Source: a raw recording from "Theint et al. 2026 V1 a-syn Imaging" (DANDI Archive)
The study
Lewy body dementias involve alpha-synuclein aggregates in cortical neurons and impaired visual perception. Thy1-jRGECO1a mice received alpha-synuclein pre-formed fibrils, which seed aggregates, or a control solution in primary visual cortex (V1), and were imaged awake through a cranial window over the following months.

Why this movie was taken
It is one of many recordings, collected to compare spontaneous and visually evoked activity between groups and over time. This awake, head-fixed mouse faced a black screen 6 months after injection; the file does not say which injection it got. Two-photon imaging, upper layers of V1. Left: fluorescence of jRGECO1a, a red calcium indicator that brightens when neurons and their processes fire; it does not report aggregates. Right: same field, rise above each pixel's 30th percentile in this clip, black 0% to white +60%; faint flickering grain is photon noise. Pixels 1.1 µm. The clip is 59.6 s of a longer recording, 150 frames about 0.4 s apart, each averaging four raw frames, so fast events are blurred. Frames were rigidly aligned; motion in depth and bleaching are uncorrected. No stimulus events are listed.

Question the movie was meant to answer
Which cells or processes change in brightness without a patterned visual stimulus, when, and how often?

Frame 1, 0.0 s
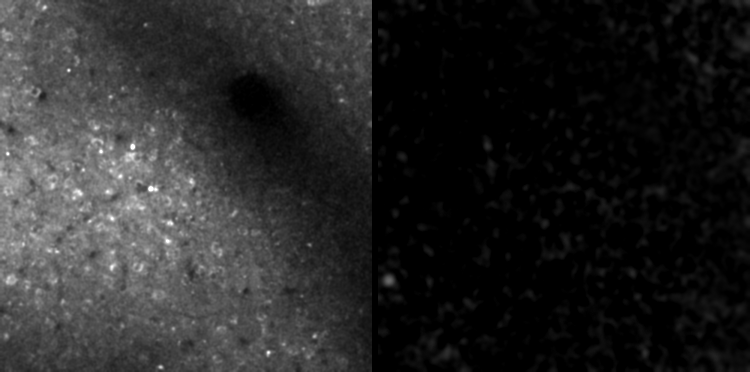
Upper-layer V1 is mostly quiet at this moment, with one modest exception: a cell body at the edge of the field stands roughly 20% above its surroundings in the activity view, and it matches a ring-shaped soma in the raw image. That cell has probably fired a spike or short burst just before or at the start of the clip.

The tissue is a sheet of Thy1-expressing neurons, mainly excitatory pyramidal cells in other work on Thy1-jRGECO1a lines [PMC6181368]. Many somata appear as rings because jRGECO1a fills the cytoplasm and is kept out of the nucleus. Between them, dendrites and axons form the diffusely glowing neuropil. The broad dark band is probably the shadow of a surface vessel, so cells beneath it are poorly sampled rather than silent. Small, intensely bright spots barely register as changes, so brightness there need not mean firing; some may be indicator stored in lysosomes, as seen in mouse cortex elsewhere [PMC4846379].

When a neuron spikes, calcium enters through voltage-gated channels, binds the indicator, and is then cleared; in Thy1-jRGECO1a lines the signal halves in about 110 to 180 ms [PMC6181368]. Facing a black screen, V1 is driven by recurrent, thalamic and arousal-related input. The recording asks which cells such input recruits, and whether alone or together; alpha-synuclein seeding could alter this, but this animal's injection is unknown.

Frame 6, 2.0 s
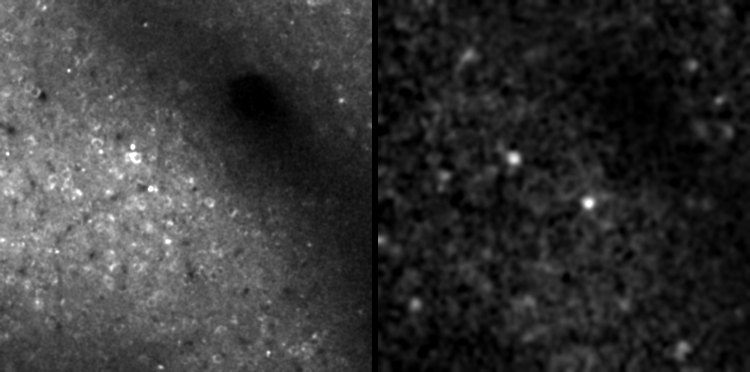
Sparse V1 neurons fire in scattered, partly overlapping groups while the mouse faces the black screen. At 0.4 s about six somata brighten together. The strongest is an irregular body from which thin arms stand out in the raw image, probably proximal dendrites filled with calcium by a burst; it fades over about 0.8 s and is gone by 1.6 s, as expected if spiking tails off and calcium is cleared. A cell in the far corner beyond the dense patch rises at 1.2 s, peaks at 1.6 s and is already dimmer now. The two brightest cells now, both ring-shaped somata in the raw image, rose weakly at 1.2 s and fell near baseline before this stronger response, so each probably fired twice. One is a close neighbour of a cell active at 0.4 s, not the same cell.

The surrounding neuropil also rises broadly now, to about 9% above its resting level on both sides of the vessel shadow. Small bright spots and cell outlines keep their usual contrast, so the tissue has stayed in place and shared synaptic or arousal-related input is the likelier cause. The cell active at the start is dark by 0.4 s, so its event was brief or already ending.

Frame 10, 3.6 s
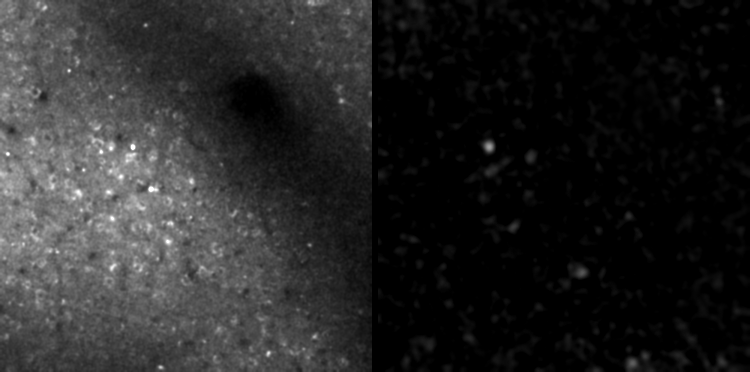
V1 moves from a broadly raised state into a quieter one, while single neurons keep firing in turn. The two cells bright at 2.0 s fade at different rates: one is gone by 2.4 s, while the other dims through 2.8 s, so they probably differed in spike number or timing. As they fade, three somata in one corner of the field brighten together at 2.4 s and are nearly dark by 3.2 s. One was already weakly active at 2.0 s, so local grouping is plausible but unproven. A soma in the dense patch then rises almost alone at 3.2 s and is fading now, as another further off brightens weakly.

Neuropil stays raised through 2.4 s, then steps down over 1.2 s to about where it began the clip. Cell rings, small bright spots and capillary gaps keep their contrast throughout, so a changed focal plane is an unlikely cause. The decline more probably means that shared input to this patch of cortex is waning, though the source of that input is not visible.

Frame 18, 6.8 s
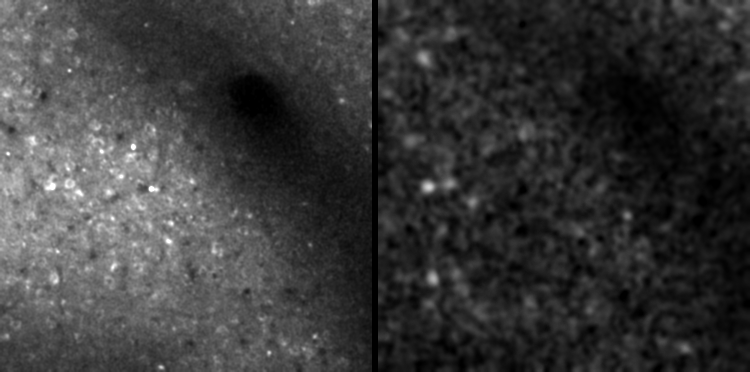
V1 stays sparse while different neurons take turns firing, then the whole neuropil rises together. The dense-patch soma active at 3.2 s is still fading at 4.0 s as another brightens. At 4.8 s a compact cell across the vessel shadow more than doubles its brightness in otherwise quiet tissue, half fades by 5.2 s and is almost gone by 5.6 s, so cells can fire without a field-wide rise. An edge cell on the opposite side peaks at 5.2 s, and a corner cell flares at 6.4 s and is dim now. One dense-patch soma behaves differently: it is active from 5.6 to 6.4 s and still the brightest now, joined by a ring-shaped neighbour, suggesting repeated spiking.

Neuropil is dimmer at 4.8 s than at 3.6 s, so the earlier low was not the trough. It then jumps by about 10% between 6.4 s and now, on both sides of the vessel. Small bright spots do not brighten with it, which argues against a change in illumination, and the fine structure of the tissue stays as usual, which argues against a depth shift. Shared synaptic or arousal-related input is therefore the better reading.

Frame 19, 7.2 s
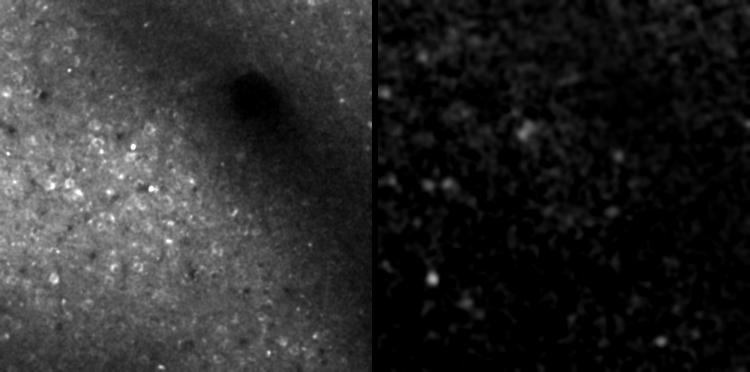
V1's field-wide rise ends within one frame, while a few neurons stay active. The neuropil falls by about 9% of its resting level in 0.4 s, back near baseline in the densely labelled tissue and less completely across the vessel. This speed is compatible with calcium clearance, because jRGECO1a signals in Thy1 lines halve in about 110 to 180 ms [PMC6181368]. Cell rings, bright spots and capillary gaps keep the same pattern from one frame to the next, so nothing points to a depth shift. The 6.8 s surge was probably a brief volley of shared synaptic or arousal-related input to many dendrites and axons, now over.

Somata that outlast this drop are probably still spiking or clearing a larger calcium load. One in the dense patch stays bright and is now the strongest, and its raw cell body brightens too. The brightest cell of 6.8 s dims to about its neighbour's level, while another nearby soma vanishes. A ring-shaped cell nearer the vessel shadow brightens, as does a separate one in the far corner, so recruitment remains sparse and staggered.

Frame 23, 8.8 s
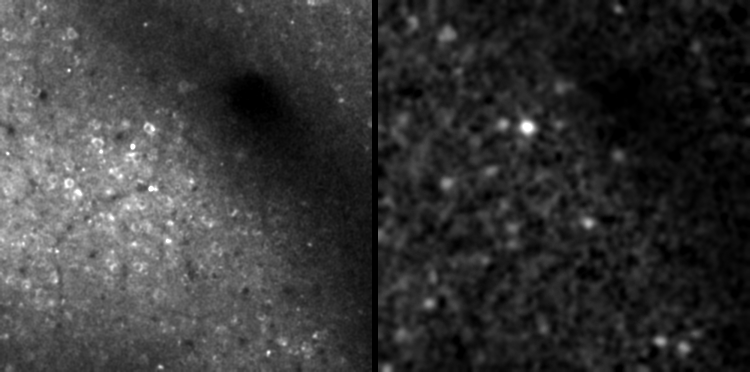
One neuron near the vessel shadow fires repeatedly while other V1 cells join only briefly. This ring-shaped soma, weak at 7.2 s, is almost the only active cell at 7.6 s, stays bright at 8.0 s, dims at 8.4 s, then becomes the brightest cell now. A rise after partial decay suggests a fresh burst rather than slow calcium clearance. Around it, a scattered group that includes close neighbours brightens at 8.0 s and has mostly faded by 8.4 s. Two adjacent corner somata are both active now but began at different times, so closeness does not ensure synchrony.

At 7.6 s the densely labelled side falls about 4% below its resting level while tissue across the vessel stays about 5% above; both are raised by 8.0 s and rise further now. Fine structure stays unchanged through this reversal, so local differences in input to the two sides are more likely than tilt. The dense-patch soma that was strongest at 7.2 s nearly vanishes within 0.4 s and returns only faintly, which the indicator's fast decay can explain if its burst had ended.

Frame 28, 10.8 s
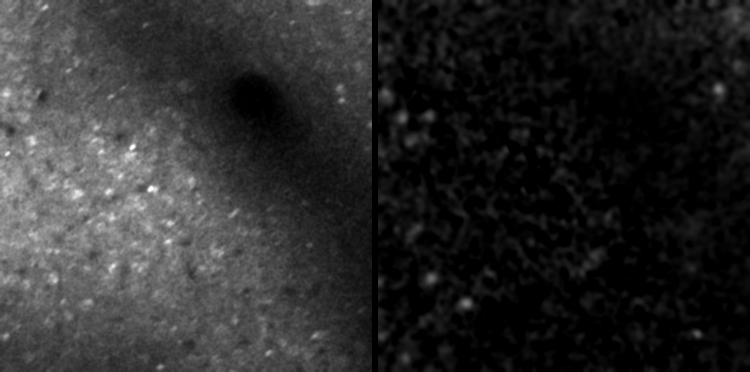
One V1 neuron's burst ends as another's begins, and then brain movement probably hides much of the activity. The repeatedly firing soma near the vessel shadow stays bright at 9.2 s but is gone by 9.6 s. Meanwhile the dense-patch soma that was strongest at 7.2 s, barely active at 8.8 s, rises again at 9.2 s, peaks at 9.6 s as its raw cell body brightens, dims by 10.0 s and vanishes by 10.4 s. It has therefore fired in at least two episodes, and a rise over two frames suggests several spikes followed by calcium clearance. A cell at the field's edge overlaps with it at 9.6 and 10.0 s, while the corner pair is mostly dim by 9.2 s.

At 10.8 s cells and small spots smear along one diagonal and ring outlines blur, suggesting that the brain moved sideways, probably with the animal. The low signal is therefore weak evidence of silence, and the burst cell's faint return is uncertain. The cell across the vessel that fired at 4.8 s brightens again at 10.4 s, before the smear begins, and is fading at 10.8 s, so a second episode there is credible.

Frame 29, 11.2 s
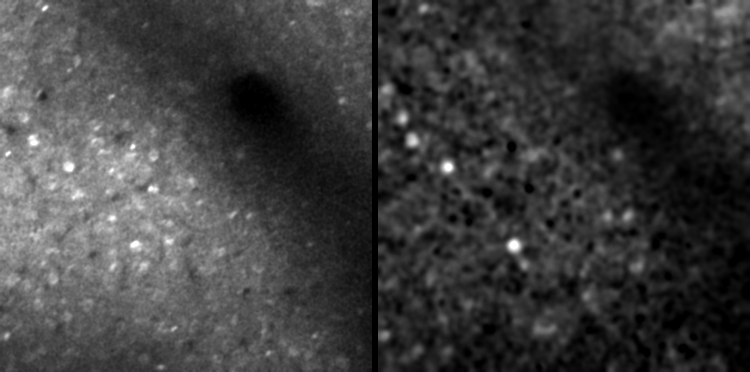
The brain is still moving, so V1's apparent surge is weak evidence of field-wide activation. The tissue pattern is further from its usual state than at any earlier moment: small bright spots lose about a third of their contrast and drop out as dark holes in the activity view, capillary gaps fill in, and outlines stay smeared along one diagonal. Neuropil rises more across the vessel, by about 22%, than in the densely labelled tissue, about 13%, unlike the more even earlier surges. Displacement, sideways and probably in depth, explains this combination better than shared synaptic input alone.

Two neurons nevertheless appear abruptly in the dense patch as compact, bright bodies, whereas neither was conspicuous at 10.8 s. Blur alone would dim a soma, so strong spiking within 0.4 s is likely, though bright somata moving into the focal plane could look similar. Two neurons near the field's edge also brighten, one of them already faintly raised at 10.8 s, making some real recruitment plausible.

The cell across the vessel is no longer active; its loss fits clearance after its event, but the movement prevents a firm reading.

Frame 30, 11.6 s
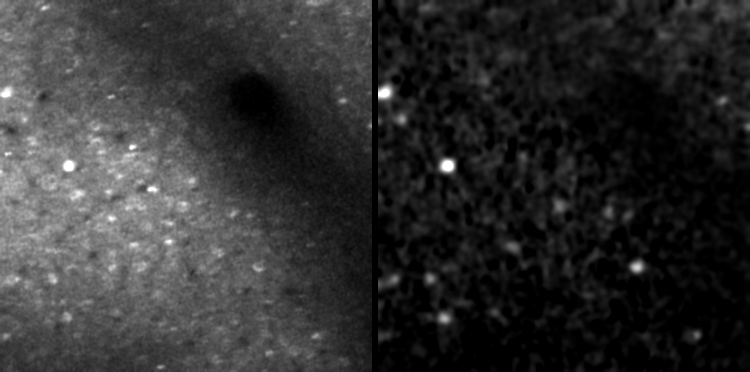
V1 is still displaced by movement, now smeared along a different direction, so individual strong somata are more trustworthy than the background. Small bright spots remain about 30% below their usual contrast and many ring outlines are stretched. Neuropil falls by roughly half across the field within 0.4 s, but with the tissue out of place this cannot be read simply as calcium clearance or as waning input.

The two dense-patch neurons now part ways. One persists and its raw soma brightens further despite the blur, so it is probably truly spiking. The other falls to a faint trace, which fits clearance after a short burst, although focus may contribute.

Other neurons stand out: one at the field's edge, a soma toward the vessel shadow, and weaker scattered cells. Recruitment therefore continues on the densely labelled side during the movement. Movement in mice often comes with arousal, which could help drive V1, but nothing recorded here shows the animal's behaviour.

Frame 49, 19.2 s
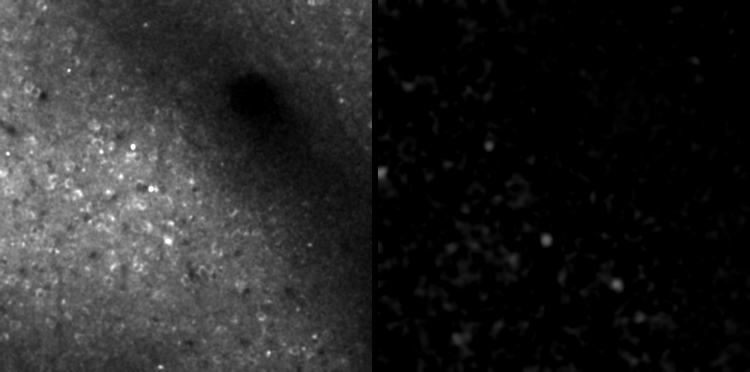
V1 comes out of the movement into its busiest phase so far, then empties, as different neurons fire and the neuropil rises and falls on its own schedule. The persistent dense-patch soma of 11.6 s is a dimmer ring at 12.0 s, as expected during clearance. Smearing returns at 12.4 s, but by 12.8 s outlines are sharp and about fifteen somata are active. Among them, a ring-shaped soma near the field's edge brightens strongly and fades by 14.4 s; at 15.2 s its adjacent neighbour is the active one. A dense-patch soma is strong at 12.8 and 13.6 s. Another soma stays raised through most of 12.8 to 15.2 s, so it probably fired repeatedly. Different somata flare at 18.0 and 18.4 s, and only a few weak cells remain now.

Neuropil stays about 6 to 9% up from 12.8 to 14.8 s, is low at 15.6 s and raised at 16.8 s. It dips to about 6% below its resting level at 17.6 s, swings up by 12% at 18.0 s, mainly on the densely labelled side, and is near rest now. Fine structure is steady through these later swings, which favours shared or regional input.

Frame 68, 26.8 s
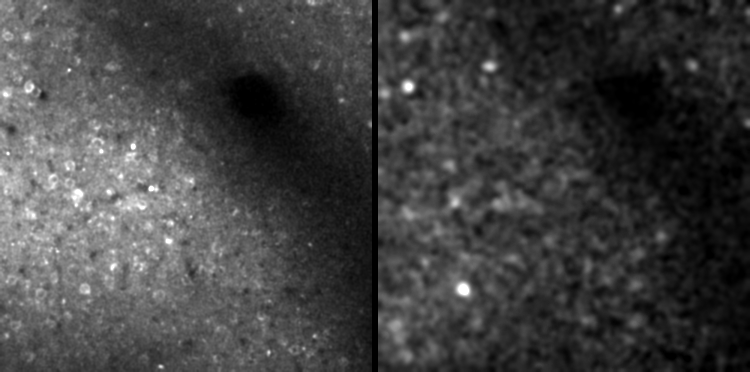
V1 sinks into its quietest state so far and then swings into its strongest neuropil rise so far, with two neurons responding far above the rest. A modest rise at 20.4 s, with several weakly active somata, gives way to near-baseline tissue. A brief movement at 22.4 s blurs spots and cells, so brightening there is uncertain. By 24.4 s neuropil is about 7% below its resting level, and almost only the cell across the vessel shadow that fired earlier stands out.

Neuropil rises at 26.4 s and is now about 17% above rest in the densely labelled tissue and 13% across the vessel. Small bright spots keep exactly their usual contrast and cell rings their pattern, unlike at 11.2 s. Neither lost focus nor brighter illumination fits this; shared synaptic or arousal-related input does.

The two strongest somata are ring-shaped, and both raw cell bodies brighten, supporting real spiking. One was moderately active at 20.4 s, so it probably fired in separate episodes. The other was weakly active at 25.2 and 25.6 s but not at 26.0 or 26.4 s, so it probably fired afresh with the field-wide rise.

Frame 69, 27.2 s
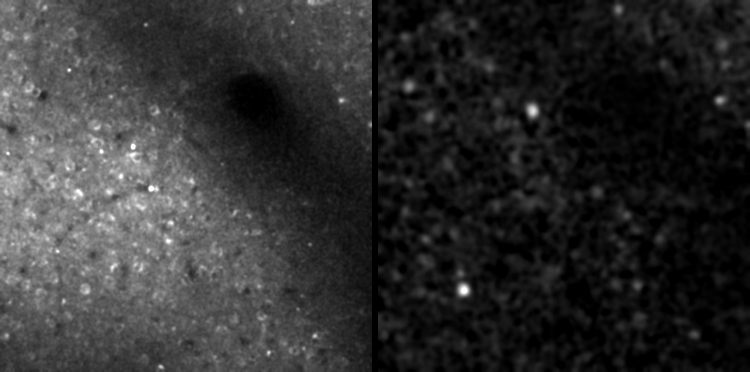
The broad rise in V1 subsides within 0.4 s, while single neurons follow separate courses. Of the two strong somata, one stays bright, standing even further above the falling neuropil, so it is probably still spiking or still clearing a large calcium load. The other loses about half of its signal as its raw ring dims, suggesting that its burst has ended.

A ring-shaped soma at the edge of the vessel shadow, inconspicuous at 26.8 s, now brightens strongly in both views. A compact spot across the vessel, next to the cell that fired at 24.4 s, also strengthens. Both rise against the general fall, which favours real, staggered recruitment.

The neuropil drops by about 10% of its resting level, the steepest fall so far, yet remains about 7% raised. With a signal half-decay of 110 to 180 ms in Thy1-jRGECO1a lines [PMC6181368], this is a plausible rate of calcium clearance once shared input stops. The tissue's fine structure is unchanged across the fall, so the surge is best read as a brief synaptic or arousal-related volley.

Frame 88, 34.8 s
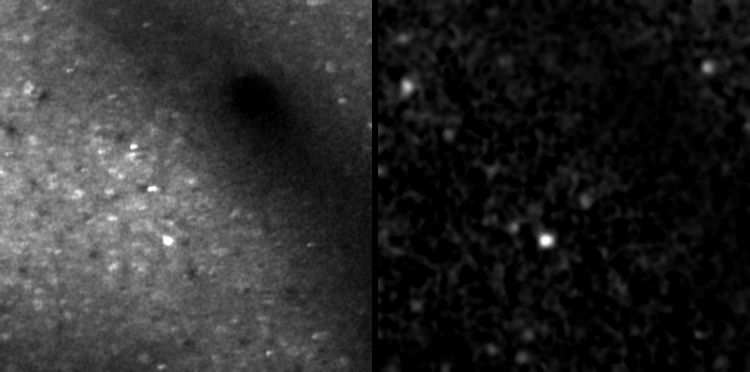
V1 falls quiet after the 27.2 s activity, then cycles through a brief recruitment and its deepest lull so far before one soma flares as the tissue moves. Both strong cells of 27.2 s are gone by 28.4 s; a different soma nearby rises then, peaks at 28.8 s and is weaker at 29.6 s.

At 31.2 s neuropil rises by about 9%, several somata near the field's edge brighten, and an irregular bright body with thin arms appears in both views, fading at 31.6 s and gone by 32.0 s. It is the same cell that was strongest at 0.4 s, when similar arms showed, so a neuron whose burst fills its proximal dendrites fits better than a stray process drifting into focus. Backpropagating spikes would do this.

By 33.2 s neuropil is nearly 10% below its resting level, with no soma clearly active and the tissue sharp. It rebounds by 13% within 0.4 s as the cell across the vessel fires again.

At 34.4 s and now, cells and spots are smeared sideways. The dense-patch soma that was strong at 13.6 s nevertheless brightens strongly, and blur alone would dim it, so spiking is likely. An edge cell active at 26.8 s is bright again, suggesting another episode.

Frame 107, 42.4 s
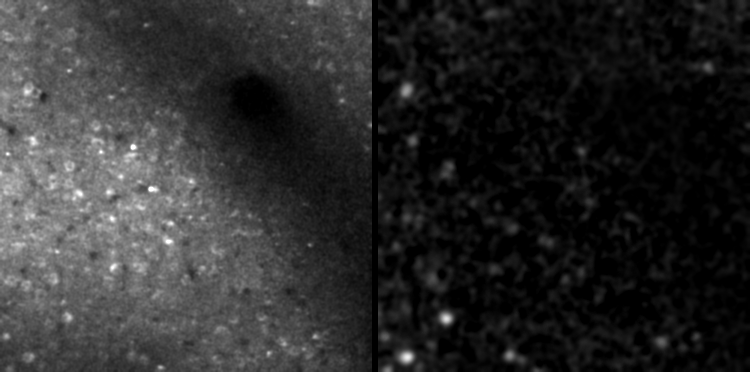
V1 quiets almost completely, then recruits a succession of different neurons without a comparable neuropil rise. The soma that flared at 34.8 s is still active at 36.0 s, when the tissue is sharp and its raw cell body remains bright, so genuine spiking now looks more likely than a depth artefact. Neuropil is raised then mainly on the densely labelled side, as another soma flares, but both cells and the rise are gone by 37.2 s. Fine structure is normal in that trough, making it good evidence of low activity.

The cell across the vessel then produces its strongest activity so far: it fires at 38.0 s, and again from 39.2 to 40.0 s, nearly tripling its brightness at 39.6 s. It does so while neuropil is at rest or, at 39.2 s, about 8% below, so this neuron is not simply following shared drive.

At 41.2 s three dense-patch somata are active together; one, a clear raw ring, peaks at 41.6 s and leaves only a faint trace now. Two corner somata have taken over, and the edge cell seen at 34.8 s is active again, probably a separate episode. This turnover fits changing recurrent recruitment, but its cause is not visible.

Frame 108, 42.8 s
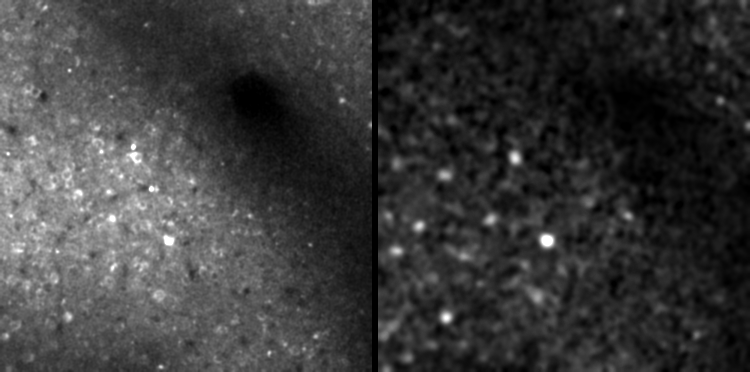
V1 recruits many neurons at once, in step with a rise of the whole neuropil. Within 0.4 s about ten somata stand out, mostly across the densely labelled side. The strongest was barely active at 42.4 s and now forms a large, bright cell body in the raw image; it is the same neuron that flared at 34.8 s and was strong at 13.6 s, so it fires in well-separated bursts. Another, toward the vessel shadow, brightens as a clear ring.

Neuropil reaches about 12% above its resting level on both sides of the vessel. The tissue was slightly blurred at 42.4 s and is closer to its usual state now, with small bright spots and capillary gaps at normal contrast. This is unlike 11.2 s, when spots lost a third of theirs. A real volley of shared synaptic input, recruiting a set of somata as it arrives, is therefore the best reading, although the small change in sharpness may add to the apparent contrast of some cells.

Of the two corner somata, one stays bright and is probably still spiking or clearing calcium. The other fades sharply, as does the edge cell, which fits clearance after short bursts.

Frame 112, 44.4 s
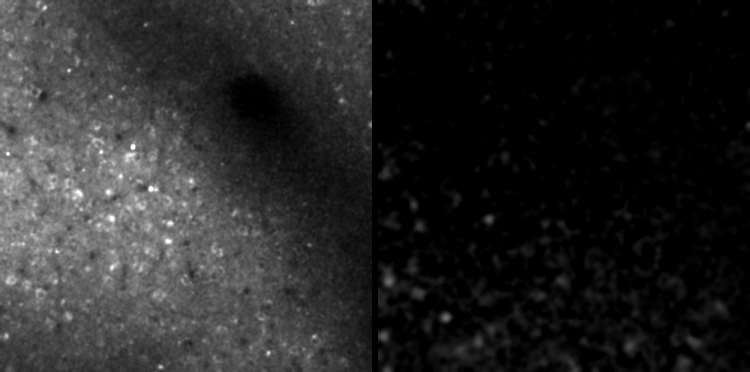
V1's cluster of active neurons disperses as individual cells run separate calcium courses, ending in a field largely at baseline. The strongest soma of 42.8 s is still bright at 43.2 s and gone by 43.6 s, with its raw cell body dimming alongside, as expected if its burst ends and calcium is cleared. A second dense-patch soma, weak at 42.8 s, climbs to a plateau at 43.2 and 43.6 s, then fades to a faint trace, probably after several spikes.

The surviving corner soma vanishes at 43.6 s as neuropil rises and a few spots brighten briefly across the vessel, then returns at 44.0 s. Small bright spots lose about a sixth of their contrast at 43.6 s, so a slight shift of the tissue probably explains this gap better than clearance, though renewed spiking is possible.

Neuropil then falls to its resting level within 0.4 s, least along the edge farthest from the vessel. By then the tissue is back in its usual state, and its pattern hardly changes during the fall, so the quiet now is real. The uneven loss more probably reflects regional differences in input than tilt.

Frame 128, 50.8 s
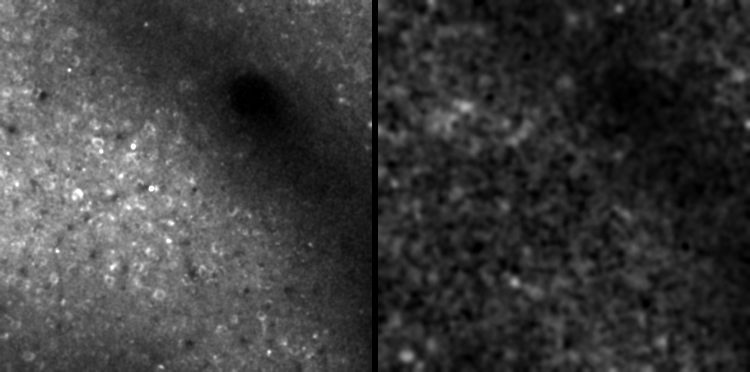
V1 passes from a quiet spell into a broad, staggered recruitment of neurons, then into a neuropil rise with few strong somata. After a modest rise at 45.6 s, the cell across the vessel fires strongly and almost alone at 46.0 s, and two neighbouring somata fire together at 46.4 s; all are gone by 47.6 s. From 48.4 to 50.0 s about five to thirteen scattered cells are active in each frame, mostly on the densely labelled side. Several of the strongest cells of 48.8 s fade within 0.8 s, while others outlast them, including one near the vessel shadow. A corner soma flares at 48.4 s, dips, is strong again at 49.2 and 49.6 s and is absent now, so it probably fired at least two bursts.

Neuropil now rises by about 12% on both sides of the vessel. An irregular brighter patch in the dense region, without a clear cell outline, may be locally driven dendrites and axons. The dark holes in the activity view are where small bright spots or capillaries sit: their raw contrast is unchanged, and they simply do not share the rise. That favours a calcium signal from shared synaptic or arousal-related input over a depth shift.

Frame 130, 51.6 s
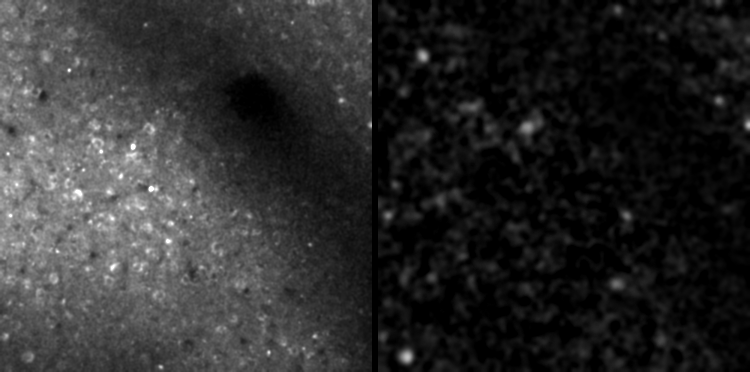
V1's neuropil rise subsides within 0.4 s, leaving a few neurons that fire on separate schedules. By 51.2 s tissue on both sides of the vessel has lost roughly half or more of its rise, and it settles further by now. The fine structure of the tissue is nearly the same before and after, and jRGECO1a in Thy1 lines decays fast enough to allow such a fall [PMC6181368], so the end of a shared volley of input explains it better than a depth shift. The irregular patch fades with it to faint traces, as locally driven dendrites and axons would if their drive stopped.

Somata change against this fall. Several stand out at 51.2 s: one near the field's edge, also active before the neuropil surge, is still bright now, while a close neighbour and a dense-patch cell have nearly vanished, fitting briefer bursts. A corner soma, already active at 50.0 s, dims through 51.2 s and is stronger now, suggesting renewed spiking. The ring-shaped soma toward the vessel shadow that fired repeatedly near 8 s also brightens late, as do two weaker cells, so recruitment remains staggered.

